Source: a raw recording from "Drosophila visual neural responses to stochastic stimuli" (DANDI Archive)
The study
The authors alter ion channel expression in single cell types of the fly motion-detection circuit and ask how the timing of excitatory and inhibitory inputs relates to the speed tuning of the direction-selective T4 (light-edge) and T5 (dark-edge) neurons.

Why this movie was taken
It is one of many recordings made to compare manipulated and control flies. This living female, going by its label (T4T5_GC6f_CacRNAi), is a genetic control carrying a cac RNAi transgene with no target cell type. T4 and T5 in the optic lobe express GCaMP6f (brighter when calcium rises), imaged by two-photon. Left: fluorescence, fixed contrast. Right: dF/F against each pixel's 25th percentile in this clip (black -98.2%, white +314.7%). The clip runs 0 to 59.69 s, 195 frames about 0.31 s apart, each averaging 4 raw frames; times assume 13 Hz (the series header says 3 Hz). It covers only raw frames 1-780 of 12762. The session used visual stimuli, but what was shown here is not stored; stripes or uniform flicker are probably stray stimulus light. Stored frames appear motion-corrected, and 148 strongly shifted raw frames were moved back, so black margins, jumps and edge artefacts are possible. No bleaching correction; scale and orientation unknown.

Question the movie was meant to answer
Does calcium in T4 and T5 change during this minute in a control fly, and if so, where and when?

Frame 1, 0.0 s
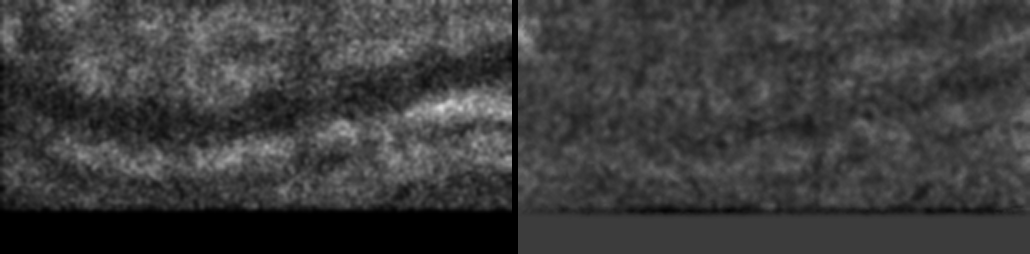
T4 and T5 are the fly's first strongly direction-selective neurons. From other work, T4 dendrites in the innermost medulla layer collect inputs about light edges, and T5 dendrites in the outermost lobula layer collect inputs about dark edges. Each cell compares excitation and inhibition arriving with different delays from neighbouring points in space, so it depolarises most to motion in one direction. Calcium then enters, and the axons signal in one of four lobula plate layers, one per direction. GCaMP6f reports that calcium. The study alters channels in single circuit cell types to shift input timing. Here the RNAi against cacophony, a presynaptic voltage-gated calcium channel, has no target cell, so the circuit should behave normally.

The labelled arbors form a broad, patchy territory and, across a dim gap with little labelled neurite, a thin curved band that is brightest toward one end. These are probably separate neuropil layers, but which ones cannot be settled without orientation. The brighter stretch may simply hold denser arbors or more indicator.

The neurons now appear close to resting calcium: dF/F is low and grainy almost everywhere, with no layer clearly active. Slight elevations at the lateral edges could be weak activity or motion correction.

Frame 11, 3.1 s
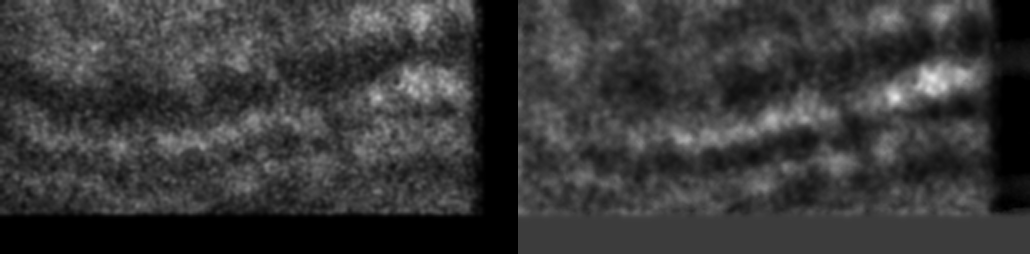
T4 and T5 stay near resting calcium from 0 to about 2.2 s: the arbors keep their brightness, dF/F remains low and grainy, and no layer rises above the noise. The absence of a response fits cells receiving no effective motion, but the stimulus is unknown, so it says nothing about whether the circuit works normally.

At 3.1 s the thin curved layer seems to light up in dF/F, but this is probably displacement rather than calcium entry. The whole set of layers has shifted together, placing labelled neurites over what was the dim gap, and each bright dF/F band is paired with a dark one where the arbors used to lie. The arbors' own fluorescence is no brighter, if anything slightly dimmer. The labelled layers also look jittery at 2.5 s, so the brain may have begun moving then, perhaps as the fly contracted muscles, although imperfect motion correction could contribute. A small calcium change hidden beneath the shift cannot be excluded.

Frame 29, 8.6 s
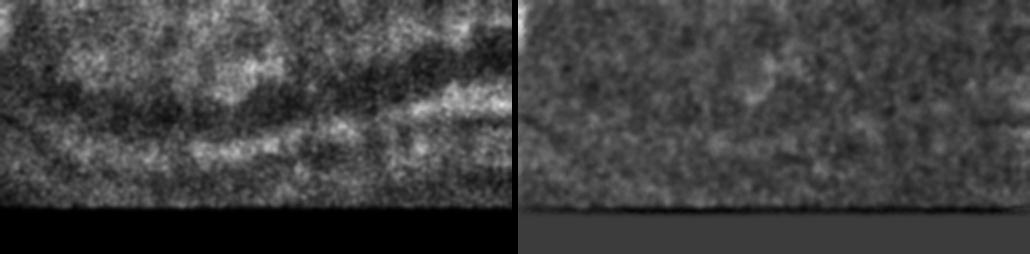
The layers are back in place by 4.0 s, and the strong dF/F bands vanish with the shift, which supports brain displacement rather than calcium entry at 3.1 s. From then to 7.7 s, T4 and T5 stay near baseline, with dF/F low and even across both territories. The arbors do become sharper and somewhat brighter against the gap, probably because the brain is settling back into the focal plane.

From about 8.0 s the whole field slowly brightens, the gap as much as the arbors. Calcium would favour the labelled arbors, so this is most simply stray stimulus light, and the display was probably starting to brighten.

At 8.6 s a small patch of neurites in the broad territory, bordering the gap, brightens above that general lift in both fluorescence and dF/F. Neighbouring arbors hold their position and no dark partner band appears, so this is the first good candidate for a local calcium rise. T4 and T5 arbors map visual space, and T4 responds to moving brightness increments (PMC5582866), so a few T4 cells may be seeing a light edge in one part of it, though what was shown is not stored. The rise is modest and seen once, so a small out-of-plane movement remains possible.

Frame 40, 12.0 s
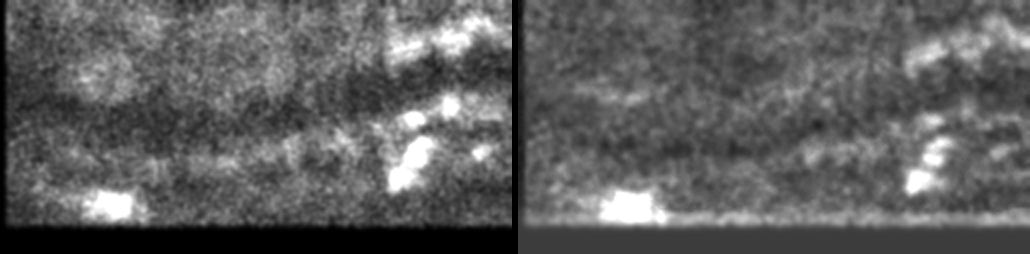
T4 and T5 now produce clear local calcium rises in one part of the map after another, while stray light keeps climbing in gap and arbors alike. The patch bordering the gap, only a candidate at 8.6 s, strengthens through 9.2 and 9.8 s in place while nearby arbors stay put, which makes calcium entry much more likely than focus drift. From 9.5 s, neurites beyond the curved layer, roughly across from it, brighten too. Both fade from 10.2 s and little remains by 10.5 s, although the layers shift and blur then. The darkened block at 10.8 s is a realignment edge, not inhibition.

At 11.1 s a different group lights up at one lateral edge. Over the next 0.9 s the bright patch travels along the outer margin, beyond the curved layer, by almost a fifth of the imaged width, far more than the tissue moves. New neurites must be joining as others fade, as expected if an edge is sweeping across the eye and its retinotopic image crosses the neuropil.

Near the opposite end, neurites in several aligned layers begin to rise at 11.7 s and are intense at 12.0 s, perhaps because they share a point in visual space. Some patches have abrupt straight edges there, so their exact shapes are uncertain.

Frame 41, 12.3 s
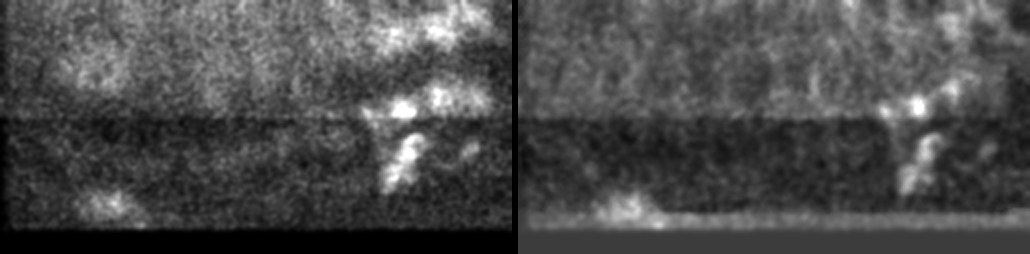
The active T4 and T5 neurites are still close to their calcium peak. The two spots in the curved layer stay about as intense as 0.3 s earlier, and the bright stretch of the broad territory facing them has hardly faded. This fits continued calcium entry, or entry that has only just stopped.

The sudden darkening below a straight line crosses active arbors and gap alike. About half of the signal is missing there from this frame average, so it is lost data, not inhibition. Allowing for that loss, the cluster beyond the curved layer is no weaker than at 12.0 s. The patches keep nearly the same arrangement while shifting slightly with the tissue, so they are attached to neurites, which strengthens the case for real local activity.

The patch at the opposite end has moved a little farther along the outer margin, continuing the sweep seen since 11.1 s. Its apparent dimming is mostly the missing data, so its true strength is uncertain.

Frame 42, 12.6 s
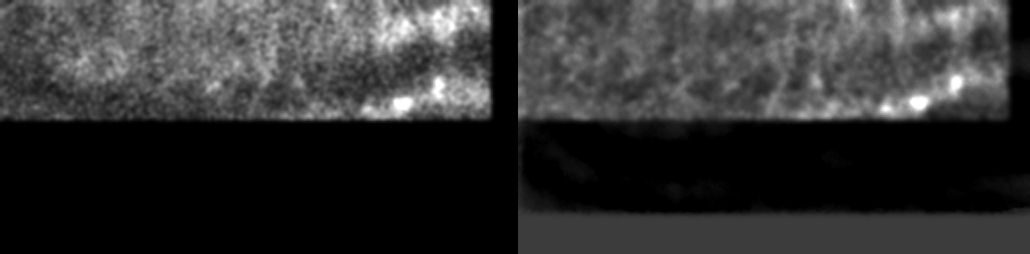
At least two small groups of T4 or T5 neurites in the curved layer still appear to hold raised calcium: their spots stay intense in fluorescence and dF/F, keeping nearly the same spacing. One sharpens into a compact spot, possibly as focus changes. Persistence over 0.3 s fits continued calcium entry, or slow clearance and unbinding from GCaMP6f. The tissue is still displaced, so the dF/F size is unreliable. The broad territory facing them stays fairly bright, while its diffuse patch at the opposite end looks weaker, a change small enough to be movement.

The cluster beyond the curved layer, and the patch sweeping along the outer margin, cannot be followed because the signal there is now missing altogether, which is not neuronal silence. The blank begins at the same straight line as the partial loss at 12.3 s.

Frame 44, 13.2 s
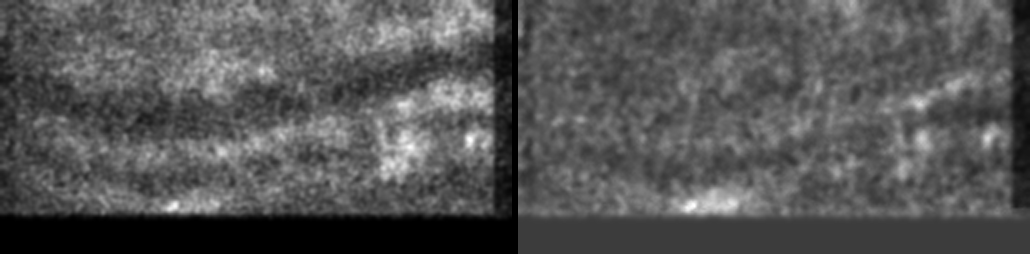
The T4 and T5 neurites in the curved layer are recovering. Their two intense spots hold position while fading in fluorescence and dF/F, clearly by 12.9 s and further by 13.2 s, leaving only weak elevation. Loss of strength without a change of place fits calcium entry ending, followed by clearance and unbinding from GCaMP6f, although a focus change could contribute. The thin dF/F line along the layer's gap-facing side may be slight residual displacement.

With the missing signal back at 13.2 s, the cluster beyond the curved layer is only modestly raised in dF/F, well below its level at 12.0 s. Its calcium has therefore fallen too, but its partial appearance at 12.9 s cannot time the decline.

Apart from the general lift from stray light, most of the broad territory is near baseline. The bright dF/F patch at the edge of the imaged tissue is probably the sweep that entered at 11.1 s. It has advanced along the outer margin to about a third of the imaged width from its start, so activity has passed on from one neurite group to the next. Missing frames hide the step between 12.3 and 13.2 s.

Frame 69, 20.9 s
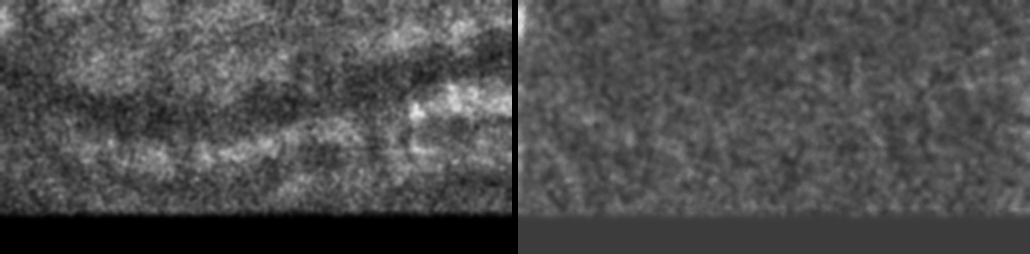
T4 and T5 return to resting calcium after the burst of local activity and stay there. The cluster beyond the curved layer and the neurite group at the tissue edge are much weaker in dF/F by 14.5 s and no longer stand out by 15.7 s. The edge group stops advancing as it fades, so the sweep ends there or leaves the imaged tissue. A faint patch at the broad territory's gap-facing border lingers to about 14.8 s. All this fits calcium being cleared and unbinding from GCaMP6f with no renewed entry, although the tissue also shifts and settles.

From 15.7 to 20.9 s, no layer rises clearly above the others. dF/F is nevertheless about a third above baseline everywhere, because gap and arbors keep the same added brightness. That is most simply steady stray light from a bright display, not a calcium rise, and the quiet fits cells that answer moving edges rather than constant light.

The curved layer keeps its bright end and small bright spots in fluorescence without matching dF/F, so these are probably denser arbors or more indicator. The dF/F spot at the far lateral edge from 18.5 s touches the image border and is probably shifted tissue.

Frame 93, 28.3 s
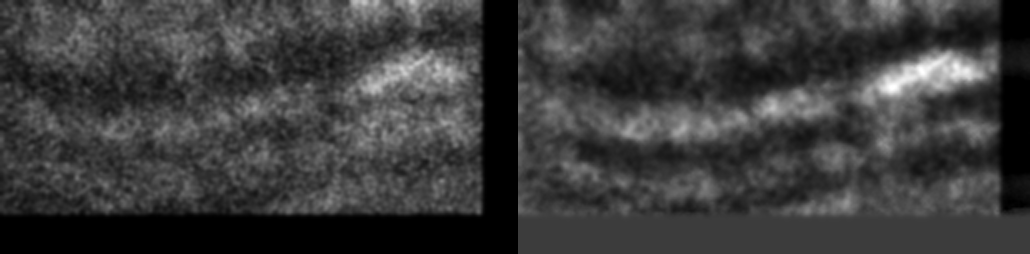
Stray light falls from about 21.5 to 25 s in gap and arbors alike, so the display was probably darkening, and T4 and T5 then become locally active again. At 24.3 and 24.6 s a small patch in the broad territory, near its gap-facing border, brightens while the layers stay in place, and it is gone by 24.9 s. It lies beside the patch of 9.2-9.8 s.

A stronger rise follows at the curved layer's bright end and in neurites beyond it. Both brighten in fluorescence and dF/F at 27.1 s, are strongest at 27.4 s and are still raised at 27.7 s, with no displacement of the layers and no dark partner band. Three successive frames make local calcium entry very likely. T5 responds to moving brightness decrements (PMC5582866), so T5 cells may be answering a dark edge, but cell type cannot be told here.

From 28.0 s the brain has probably moved again, as at 3.1 s. At 28.3 s the curved layer lies over the former gap, and the strong dF/F bands have dark partners, while its arbors are no brighter and look blurred. This is not a layer-wide response, and it hides the recovery. Movement soon after activity could reflect the fly becoming active, but that is a guess.

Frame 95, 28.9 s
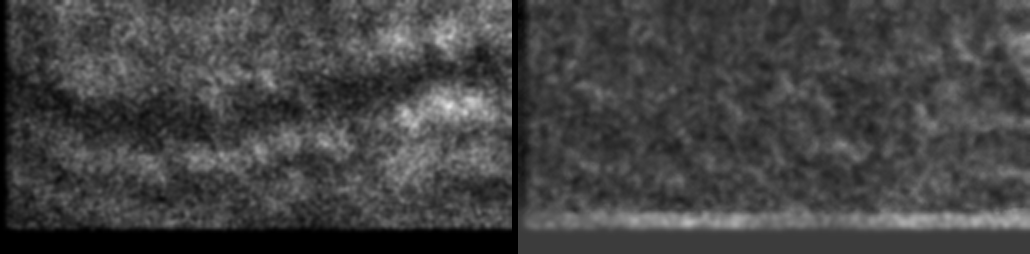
T4 and T5 are back near resting calcium at 28.9 s, and what ended was probably a brain movement rather than a neural response. At 28.6 s the curved layer still lies over the former gap, with its strong dF/F band beside a dark partner. Within the next 0.3 s it returns to its usual place and both bands vanish together. The arbors look sharper and, if anything, brighter as dF/F collapses, the opposite of what calcium clearance would produce, so this supports the displacement reading of 28.3 s. The movement therefore came and went in about 1 s, perhaps a brief muscle contraction.

The curved layer's bright end and the neurites beyond it, raised at 27.1-27.7 s, no longer stand out clearly. Their calcium had largely cleared within 1.5 s of its peak at 27.4 s, but the shift hid its decline. The remaining faint dF/F flecks are close to noise, and the even edge line is realignment.

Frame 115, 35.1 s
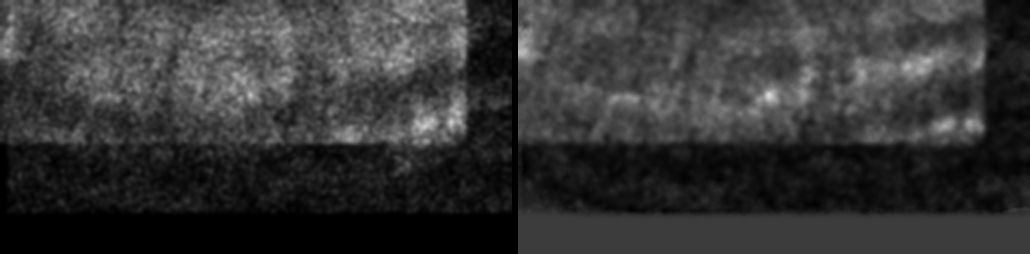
T4 and T5 stay at resting calcium from 28.9 to 32.9 s, with low, even dF/F across the layers. Small bright spots in the curved layer lack matching dF/F, so they are probably dense arbors or more indicator.

From about 33 s gap and arbors brighten together again, as they did from 8 s, so stray light is returning and the display is probably brightening. At 33.8 s a compact neurite group just beyond the curved layer becomes intense in fluorescence and dF/F, and stays so at 34.2 and 34.5 s. The visible layers hold their usual place at its onset and no dark partner appears, so this is very probably local calcium entry in one or a few cells. It lies within the cluster active at 12.0 s, not at the site of 27.1 s, so neurites seeing the same part of visual space may be responding to a second light edge, though what was shown is not stored.

From 34.5 s, and clearly by 35.1 s, the imaged tissue has shifted in the opposite sense to 28.3 s, with the broad territory now over the former gap. The dF/F bands there largely follow this displacement. Partly missing data cover the active group's former position, so its recovery cannot be timed and the darkening is not inhibition.

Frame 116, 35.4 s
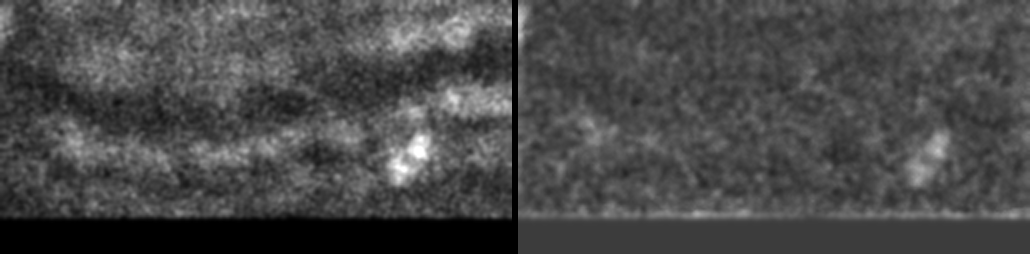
A few T4 or T5 neurites just beyond the curved layer, near its bright end, still hold raised calcium, about 1.6 s after their rise at 33.8 s. With the signal restored at 35.4 s, they reappear as two adjoining intense patches with a matching dF/F rise and no dark partner. Lingering calcium, slow unbinding from GCaMP6f or renewed entry could each explain this; the missing data at 35.1 s hide which. The second patch extends the group seen at 34.2 s, so a neighbouring neurite may have been recruited.

The rest of the circuit is near resting calcium, beneath a general lift from stray light. The layers are back in their usual places, and the dF/F bands of 35.1 s have vanished within 0.3 s, confirming that displacement produced most of them. A faint dF/F patch toward the curved layer's opposite end is too weak to call activity. So the calcium signal is confined to a few neurites, not layer-wide.

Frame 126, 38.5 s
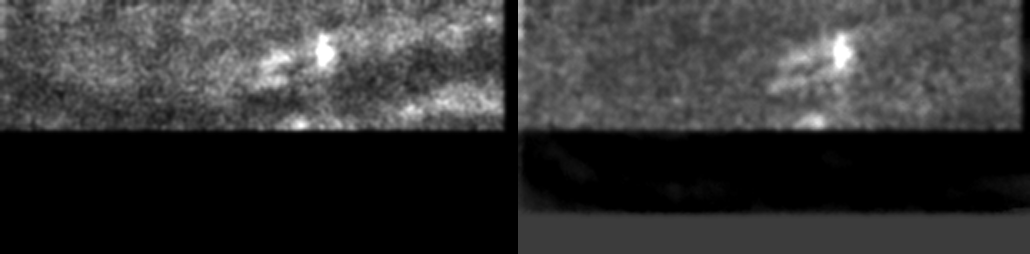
A few T4 or T5 neurites recover, then a different group becomes active while stray light keeps rising. At 35.7 s the two patches beyond the curved layer are still intense, and arbors across the gap, in the broad territory facing them, brighten too. The patches then fade in place, most of the way by 36.3 s and fully by 36.6 s, as expected when calcium entry stops and calcium clears.

After a brief blur at 36.9 s, probably brain movement, a compact spot at the broad territory's gap-facing border brightens at 37.5 s and becomes intense by 37.8 s. Spots roughly opposite, in and just beyond the curved layer, rise with it while the layers stay in place, so this is very probably calcium entry. From 37.8 s a thin process also appears, running from the border spot into the gap toward the curved layer, which favours connected neurites over separate cells sharing a retinotopic position. This column lies beside the group that has just faded, as if activity had stepped along the map.

By 38.2 s adjacent streaks have joined the first spot, suggesting that more neurites were recruited, and they persist at 38.5 s. The curved-layer spot is still raised then, but missing data hide the neurites beyond it.

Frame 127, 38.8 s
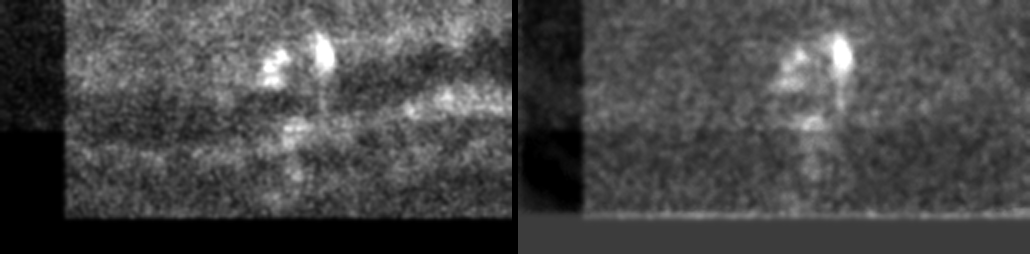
A column of T4 or T5 neurites spanning several layers holds raised calcium at 38.8 s, more than 1 s after this event began. The intense spot at the broad territory's gap-facing border persists, and the adjoining streaks have brightened into compact patches, so calcium entry probably continues or has only recently stopped there.

The thin process running from the intense spot across the gap toward the curved layer, first seen at 37.8 s, is now brighter in fluorescence and dF/F. It ends slightly to one side of the curved-layer spots, so continuity with them is not proven. From other work, T4 and T5 neurites link their dendritic layer to the lobula plate. A focus shift is a weaker explanation, because the process has stayed in the same place and strengthened along with the spot.

With the signal back, weaker patches appear in and beyond the curved layer. Partly missing data still dim them, so the fainter curved-layer spot is not evidence of recovery. Elsewhere the layers remain near rest.

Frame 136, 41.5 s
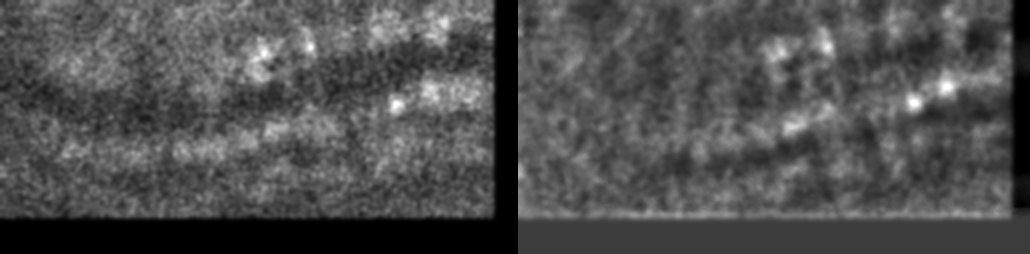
The neurites active at 38.8 s recover unevenly. By 39.7 s, the patches in and beyond the curved layer no longer stand out. The spot and neighbouring patches at the broad territory's gap-facing border stay intense until 40.3 s, then weaken sharply at 40.6 s. The spot therefore held high calcium for about 2.5 s, probably through prolonged or repeated entry. Different parts of the same cells, or different cells, could explain the unequal timing. The process crossing the gap also persists to 40.3 s and then fades with the spot, which fits a calcium signal but does not prove continuity.

Recovery at the border is incomplete: both sites stay partly raised at 40.9-41.2 s, and at 41.5 s they brighten slightly again in fluorescence and dF/F. This is probably lingering calcium with a small renewed entry in the same neurites.

The tissue has shifted again at 41.5 s, with paired dF/F bands along the layers. The two dF/F spots near the curved layer's bright end are probably part of that displacement, because they mark spots that are bright at rest and show little rise once the shift is allowed for.

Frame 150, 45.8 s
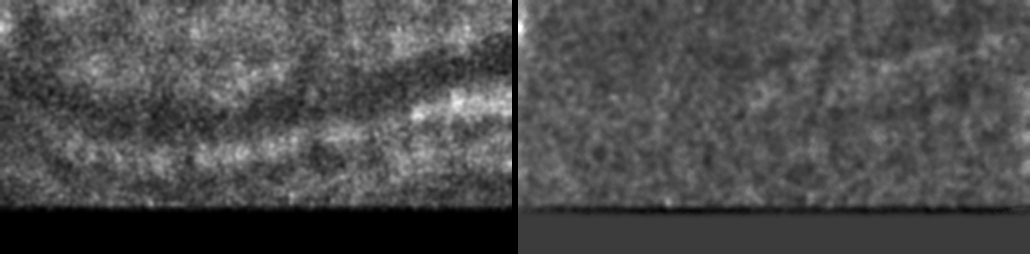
T4 and T5 return to resting calcium after 41.5 s and stay near it through 45.8 s. The border spot is back at rest by 41.8 s, while its neighbour stays raised then and recovers by 42.2 s, so the event that began at 37.5 s lasted over 4 s in some neurites. Displacement alone should not make particular neurites brighten and fade relative to their own layer, so calcium clearance is likely, although blur at 42.2 s may hasten the apparent decline.

The long dF/F band along the curved layer at 42.2 s is probably brain movement: it has a dark partner, the arbors are no brighter, and it vanishes when they return.

Two faint flecks at 43.7 s do not persist, and the weak streaks near the broad territory's border at 45.8 s are close to noise. A uniform lift of gap and arbors remains, as at 15-21 s, so stray light is steady and no motion response accompanies it. The curved layer's bright end, without matching dF/F, again suggests dense arbors or more indicator.

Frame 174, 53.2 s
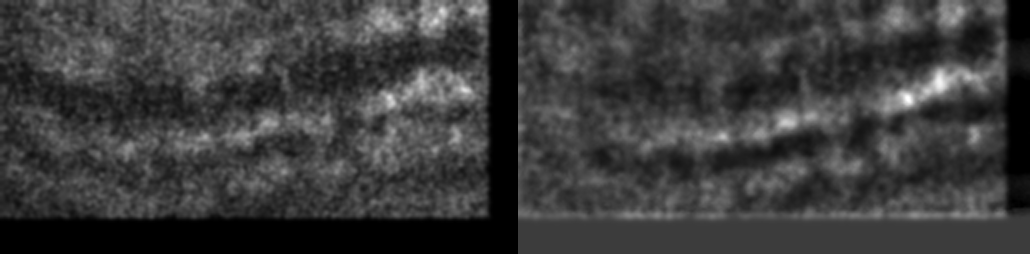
Stray light falls from about 46.5 to 50 s in gap and arbors alike, so the display is probably darkening, and T4 and T5 become locally active during and just after this. At 48.3-48.9 s, two small spots midway along the curved layer and a patch across the gap in the broad territory brighten in place over three frames and are gone by 49.5 s. A brief response in a few cells is likely, though weak.

From 50.2 s calcium rises at the curved layer's bright end. At 50.8 s it is far above its usual resting level and an arching process beyond it brightens too. The layers hold position, so calcium entry fits better than displacement. Activity then waxes and wanes, strong again at 51.7 and 52.6 s, with neurites beyond the layer and in the broad territory across the gap also raised around 51.7-52.0 s. It therefore lasts about 2.5 s or more, and occupies the same end as the 27.1 s rise, which also followed a fall in stray light.

At 53.2 s the brain has probably moved again: the strong dF/F bands have dark partners, while the arbors are dimmer. This is not layer-wide calcium entry, and it hides the recovery.

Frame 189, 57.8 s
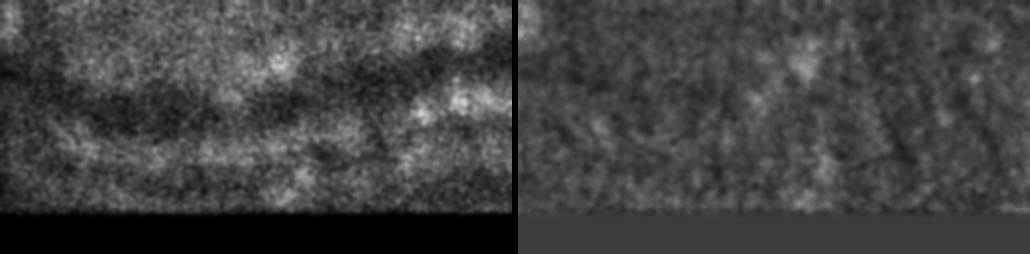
T4 and T5 settle at resting calcium after repeated brain movements, then a small group of neurites becomes active. The layers are displaced at 53.2-53.5 s, return briefly at 53.8 s, and are displaced again from 54.2 to 55.1 s, with paired bright and dark dF/F bands whenever the shift is large. By 55.4 s they are back and the bands are gone, which supports movement over layer-wide calcium entry. Through 57.2 s dF/F is low and even. The curved layer's bright end keeps its fluorescence without matching dF/F, as expected for dense arbors or more indicator.

From about 57 s gap and arbors begin to brighten together, as they did from 8 and 33 s, so stray light is probably returning. At 57.8 s, after a hint at 57.5 s, a patch at the broad territory's gap-facing border, with a weaker one beside it, brightens in fluorescence and dF/F. Neurites beyond the curved layer, roughly across from it, rise too, while the curved layer between changes little. The layers hold position and no dark partner appears, so local calcium entry is likely. Both sites match those active at 9.5-9.8 s, which also came early in a brightening, so the same part of the map may be answering a repeated stimulus. The rise is still moderate, so a focus shift remains possible.

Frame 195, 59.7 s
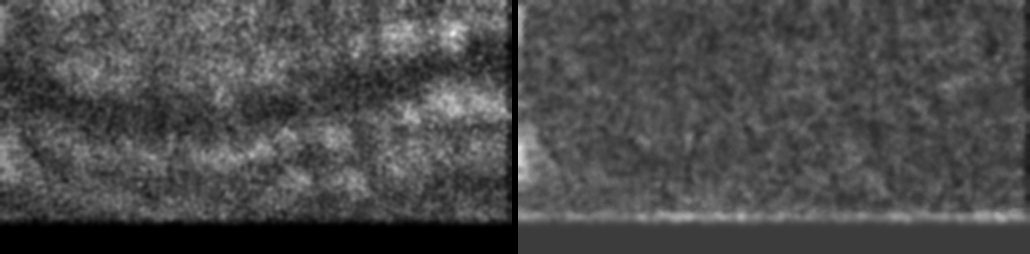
A small group of T4 or T5 neurites completes a brief calcium event, which makes the 57.8 s rise very likely real. Calcium keeps building until 58.5 s: the patches at the broad territory's gap-facing border intensify and join into a streak, while neurites beyond the curved layer brighten in parallel and the layers stay in place. Both sites weaken together from 58.8 s and are close to baseline by 59.4 s, as expected when entry stops and calcium clears. Their shared timing favours connected neurites or cells driven by the same point in visual space, but the curved layer between them barely changes, so continuity is unproven.

At 59.7 s a new patch brightens at the lateral border, beyond the curved layer, while the tissue has hardly moved. It is the place where the sweep along the outer margin entered at 11.1 s, and it follows the central event in the same order and with nearly the same delay. Calcium entry is therefore probable, though it is seen in one frame.

Over this minute, calcium rose in local events, without a convincing layer-wide response. They came during or within a few seconds of changes in stray light, so visual stimulation probably drove many of them, although what was shown is not stored.

